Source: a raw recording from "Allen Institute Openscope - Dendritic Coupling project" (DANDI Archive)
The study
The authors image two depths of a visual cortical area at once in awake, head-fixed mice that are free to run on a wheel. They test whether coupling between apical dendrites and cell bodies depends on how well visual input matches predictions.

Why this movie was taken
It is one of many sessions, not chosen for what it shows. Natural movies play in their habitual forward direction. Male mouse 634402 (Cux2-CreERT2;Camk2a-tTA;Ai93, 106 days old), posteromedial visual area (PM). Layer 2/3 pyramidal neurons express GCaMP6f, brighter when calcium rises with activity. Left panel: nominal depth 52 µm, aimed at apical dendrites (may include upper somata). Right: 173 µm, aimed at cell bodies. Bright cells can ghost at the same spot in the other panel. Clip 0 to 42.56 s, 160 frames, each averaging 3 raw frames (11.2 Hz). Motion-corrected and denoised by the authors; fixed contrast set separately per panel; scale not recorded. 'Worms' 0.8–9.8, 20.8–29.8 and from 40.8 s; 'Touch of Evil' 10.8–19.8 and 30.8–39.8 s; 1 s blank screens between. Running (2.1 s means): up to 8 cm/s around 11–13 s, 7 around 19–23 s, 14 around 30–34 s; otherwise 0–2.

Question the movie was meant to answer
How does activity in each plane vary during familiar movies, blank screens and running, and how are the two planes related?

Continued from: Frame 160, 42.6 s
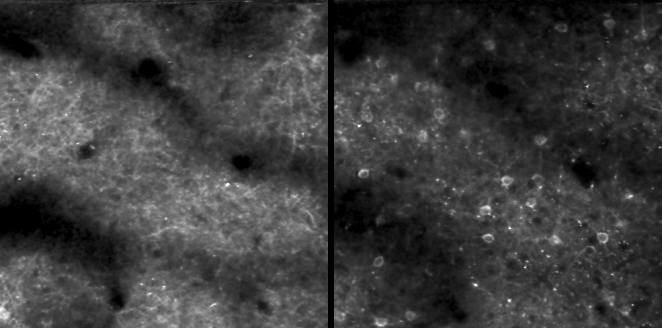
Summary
Layer 2/3 pyramidal neurons in PM receive inputs on basal dendrites and on superficial tufts, and GCaMP6f reports calcium from spikes or local dendritic events. Here the cells fired sparsely: brief bursts moved between a few neurons while most somata stayed steady. One deep neuron burst at 2.1 s and again at 22.2 s, about 1.4 s into "Worms", but also fired more weakly in the blank at 20.1 s and in "Touch of Evil" at 34.0 s. Another saturated late in both complete "Worms" passes (by 7.5 and 27.6 s) and once in "Touch of Evil" (17.4 s). Early in "Touch of Evil", a central soma, then medial dendrites in both planes, repeated in order (11.5–12.3 and 31.6–32.4 s). An arched superficial branch flared just after four film onsets (11.0, 21.1, 31.1 and 41.2 s), the last without running. Lateral deep dendrites joined only the three with running. By 42.6 s the population was nearly quiet again.

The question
Partly. The pattern of active cells and dendrites recurs between passes of the same film, closely at the start of "Touch of Evil" and the start and end of "Worms" (spatial correlations up to about 0.8–0.9), and is mostly unrelated between films apart from a shared onset pattern. Repeats can fail: early in the third "Worms" the earlier burst is absent. Blanks are not silent: a superficial body and a deep spot are active in both blanks after "Worms" (9.6–10.7 and 30.5 s), and two deep cells fire at 20.1 s. Running has no consistent broad effect. The neuropil of both planes rises and falls together by only a few percent, and is lowest just after the fastest bout (35–36.5 s). This shared change could be neural or vascular. The lateral dendrites respond at the three onsets with running and not at the two without, too few to separate film from arousal. Individual structures in the two planes sometimes change together (12.3 s), sometimes apart (29.2 and 41.2 s). Bright shallow bodies over deep somata are probably ghosts, and no tuft was traced to its soma, so coupling remains unmeasured.

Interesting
1. The arched superficial branch and the thin process joining it behave separately. The arch flares at film onsets, while the presumed trunk is clearest near the end of "Worms" (9.1 and 29.2 s), when the arch brightens only weakly. This could be branch-specific dendritic calcium or two neurons' dendrites lying together. I am confident of the difference, unsure of the cause. Sparse labelling with a structural marker and z-stack tracing would decide.

2. The arch and lateral deep dendrites share three activations, but at 41.2 s, with the mouse still, the arch fires alone. They are therefore probably not simply one cell firing as a whole. Onset input common to both, with running adding to the lateral cell's drive, would fit. Confidence is good for the dissociation, low for the mechanism. Many onsets sorted by running, pupil tracking and running bouts in long blanks would test it.

3. The build-up neuron's dendrites strengthen slowly before its soma saturates, in both complete "Worms" passes. In the first a small soma transient at 5.1 s came before them, suggesting spikes; in the second none was visible. A few spikes could explain both, as could dendritic input preceding output. Confidence is low. Raw fluorescence at higher frame rate, with somatic voltage imaging or patch recording, would separate them.

